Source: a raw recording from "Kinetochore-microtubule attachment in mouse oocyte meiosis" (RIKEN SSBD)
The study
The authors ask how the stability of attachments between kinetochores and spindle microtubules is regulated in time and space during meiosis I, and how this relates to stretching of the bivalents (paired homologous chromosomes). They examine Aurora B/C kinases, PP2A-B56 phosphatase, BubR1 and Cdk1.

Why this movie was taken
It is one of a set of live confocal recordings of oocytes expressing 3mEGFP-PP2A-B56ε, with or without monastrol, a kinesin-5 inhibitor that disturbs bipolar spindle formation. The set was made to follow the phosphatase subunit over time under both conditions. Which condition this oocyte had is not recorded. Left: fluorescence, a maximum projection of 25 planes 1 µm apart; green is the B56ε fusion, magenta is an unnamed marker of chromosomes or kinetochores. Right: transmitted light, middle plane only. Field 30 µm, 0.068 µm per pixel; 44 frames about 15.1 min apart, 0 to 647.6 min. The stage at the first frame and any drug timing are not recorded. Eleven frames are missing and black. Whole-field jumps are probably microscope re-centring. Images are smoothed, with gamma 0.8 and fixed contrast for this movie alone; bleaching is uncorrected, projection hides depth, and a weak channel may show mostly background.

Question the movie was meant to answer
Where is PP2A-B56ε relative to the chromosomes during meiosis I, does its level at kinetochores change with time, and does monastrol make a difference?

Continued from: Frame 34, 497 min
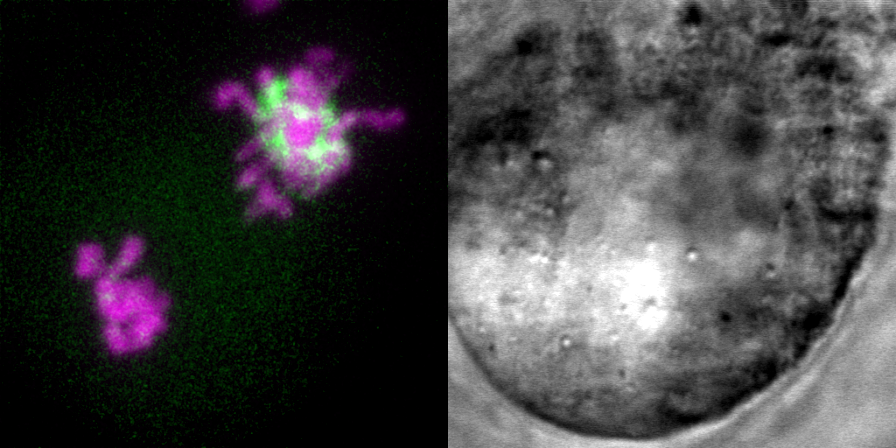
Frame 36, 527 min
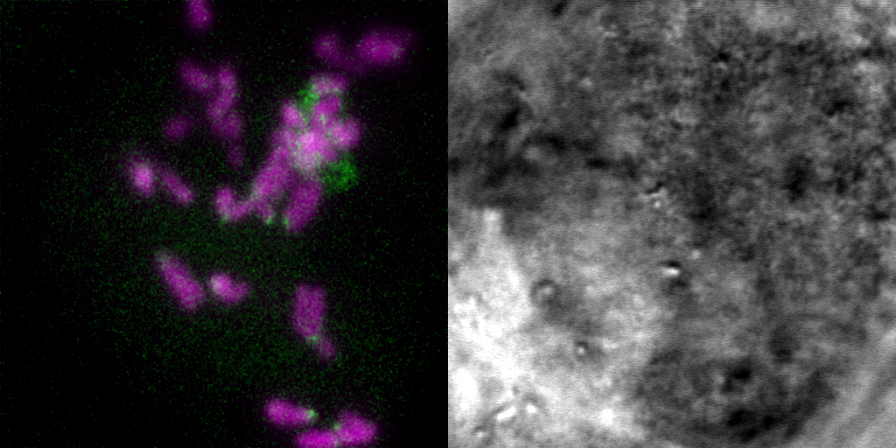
The oocyte has probably left anaphase I and is returning to a prometaphase-like state. The compact set on the intended polar-body side loosens into a row of distinct rods by 512 min, then scatters to within a few micrometres of the central cluster by 527 min, too broadly for turning alone. Rising Cdk1 activity, as normally drives entry into meiosis II, and new microtubules capturing and pushing chromosomes could explain this; loss of spindle order is an alternative.

PP2A-B56ε supports the return: foci spread from the polar-body-side set to the tips of a lone rod and then of more chromosomes, consistent with renewed recruitment at or near kinetochores. Its ring around the central chromatin keeps an oval outline about 7 µm long but loses more than half its signal in 30 min, as if a midzone structure were being dismantled, with bleaching perhaps contributing.

No furrow is visible among these chromosomes, so the polar body that seemed to be forming at 467 min may have failed to pinch off, but a single transmitted plane cannot settle this. Chromosomes beyond the cluster may be the opposite set returning to view.

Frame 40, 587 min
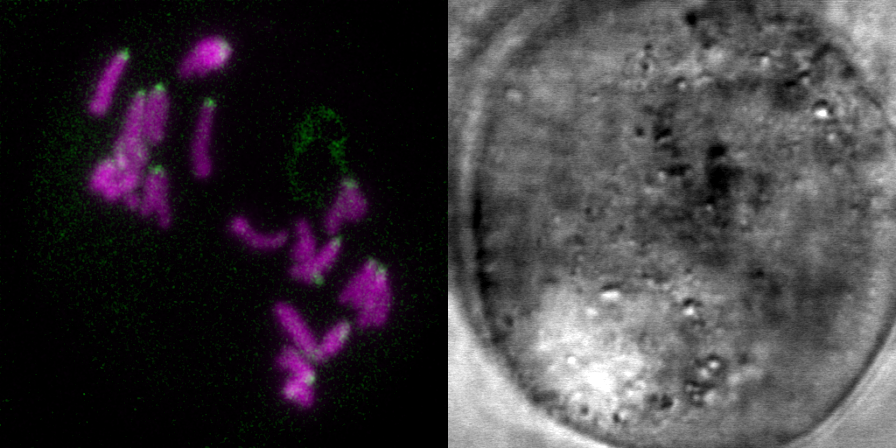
The oocyte's chromosomes are now in a condensed, meiosis II-like state, but with no metaphase plate. PP2A-B56ε marks one tip of many rods, more sharply than at 527 min, which confirms renewed recruitment at or near kinetochores. This suits dyads (sister pairs joined after homologue separation), with sister kinetochores side by side near the chromosome end. The dyads form two loose groups. Foci in the upper group mostly point the same way, so microtubules may be orienting them, but no spindle axis is evident.

The central cluster has dispersed, leaving PP2A-B56ε in a fainter, chromosome-free loop about 4 by 6 µm. Its persistence without chromatin argues against the trapped-chromatin explanation and favours a midzone or midbody remnant, perhaps seen face-on.

A rounded margin about 29 µm across now surrounds the chromosomes, far narrower than a typical 75–80 µm oocyte. Diffuse B56ε is confined within this outline throughout the imaged depth, whereas a slice near the oocyte's surface should widen below, so an oversized polar body holding these chromosomes is the likelier reading. In other mouse oocytes, furrowing deep in the cell cleaves off such large fragments (PMC7341875). Cytokinesis itself is not seen, and with the intervening hour unseen, the order of these changes is unknown.

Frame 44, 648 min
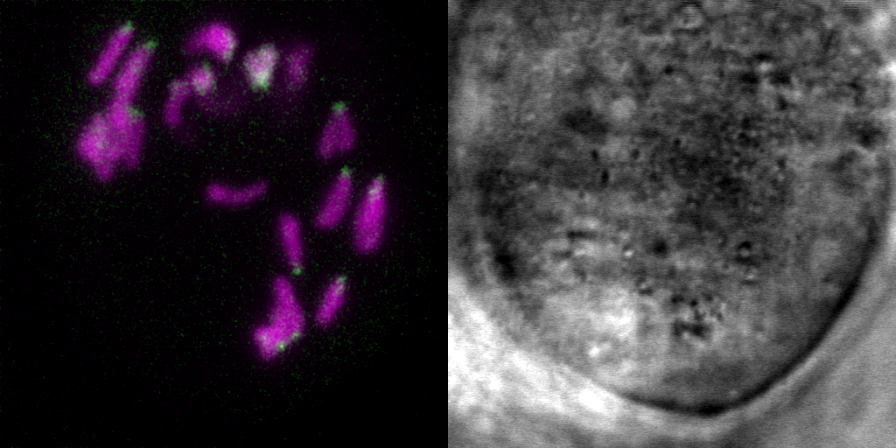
The chromosomes remain in a meiosis II-like, condensed state and still do not congress. Over an hour the two groups mostly keep their places, with small local separations: two rods that met in a V stand about 2 µm apart by 648 min, their PP2A-B56ε-marked tips pointing opposite ways.

The dyad interpretation gains support. One body has a single B56ε-marked apex with two arms opening away from it, as expected when sister arms have lost cohesion but centromeres stay joined. Another has two foci near one tip and narrows from a broad body to a rod, probably by turning about its long axis.

PP2A-B56ε persists at these tips while its loop thins to an arc, then vanishes. Midzone-remnant disassembly is likely, but chromosomes newly appearing nearby suggest a shift in depth, which could also remove it. One of these newcomers carries B56ε over its whole body, brighter than any tip, so not every chromosome is in the same state, or this one is seen end-on. Diffuse B56ε still stops at the rounded cell margin, which continues to favour an oversized polar body over an off-centre slice.

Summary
The oocyte used spindle microtubules to move its chromosomes while they recruited and released PP2A-B56ε. In mouse oocytes, PP2A-B56 at kinetochores opposes Aurora B/C and stabilises attachments (PMC7072534). At 0 min the intact nucleus largely excluded the phosphatase; it entered by 15 min and the envelope was gone by 30 min. Condensed bivalents formed an open ring by 90 min. Faint B56ε flecks gathered on them from about 105 min, became distinct inward-facing foci at 136 min and kept strengthening. The bivalents gathered and most were probably bi-oriented by 361 min, in keeping with the 4–6 h reported for this spindle (PMC7253481), although changing tilt prevents measurement of stretch. Meanwhile B56ε also coated the chromosome bodies, reaching a plateau by 392–407 min. Around 422 min the bivalents probably separated into homologues, and both pools fell to less than half. Anaphase was disordered: B56ε gathered in a midzone-like patch at 437 min, and at 467–497 min one set moved away while chromosomes lingered around a B56ε ring. Foci strengthened again on the departing set from 497 min, and by 587–648 min condensed, dyad-like chromosomes carried them at single tips, without a metaphase plate. These chromosomes lay in a body about 29 µm across, probably an oversized polar body.

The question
This movie answers the question partly. PP2A-B56ε begins mainly cytoplasmic, then concentrates at or beside kinetochores, judged from near-terminal foci. No separate marker distinguishes kinetochores from the adjoining centromere, where this isoform mainly sits in human mitotic cells (PMC6398977). Its level there does change: not detectable through 75 min, a weak excess by 105–120 min, a rise of about fourfold in focus contrast from 136 to 316 min, a plateau to 407 min, and a drop to less than half by 422 min. A second pool over the chromosome bodies rises from 181 min to 392 min and falls with it. During disordered anaphase (437–497 min) most lies at the probable midzone, and foci strengthen again from 497 min. Bleaching, focus and projection limit these values. Another oocyte of the set also lost its foci at anaphase and regained some later, but showed no comparable ring or coating; a third showed the coating. The monastrol effect is not answered, because no oocyte's condition is recorded. Apparent bi-orientation (286–361 min) and elongation (467 min) argue against active monastrol here, but not against washout.

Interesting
1. Chromosomes remained around the midzone at 467–497 min. Faulty attachments, unresolved arm linkages or imaging stress could cause this. Lagging is fairly certain; its cause is not. Another oocyte of the set also trailed a stretched chromosome, so the behaviour is not unique. Kinetochore and microtubule markers with faster imaging, plus cohesin or topoisomerase perturbation, could separate these explanations.

2. PP2A-B56ε moved from the chromosomes to a ring, which outlasted the central chromatin as an empty loop at 587 min. This suggests a midzone pool that might oppose Aurora B/C during anaphase, as PP2A-B56 with KIF4A does in mitotic cells (PMC7108865). Relocation is likely; function is unknown. Because another dividing oocyte lacked such a ring, expression level or the lagging chromosomes may matter. Co-imaging PRC1, Aurora B/C and tubulin, with photoactivated B56ε, a binding mutant and an expression series, would test this.

3. PP2A-B56ε coated whole bivalents before anaphase and left within one 15 min interval. Cdk1-dependent binding to RepoMan, as in mitotic cells (PMC4703885), could explain both. The coating is fairly certain, since the chromosome marker did not brighten with it; the anchor is a guess. A B56ε mutant unable to bind RepoMan and a Cdk1 sensor would test it.

4. Foci returned on dyad-like chromosomes in what is probably an oversized polar body, although cytokinesis was not seen. Confidence is moderate for both. Whole-cell membrane imaging would settle which chromosomes stayed in the oocyte.

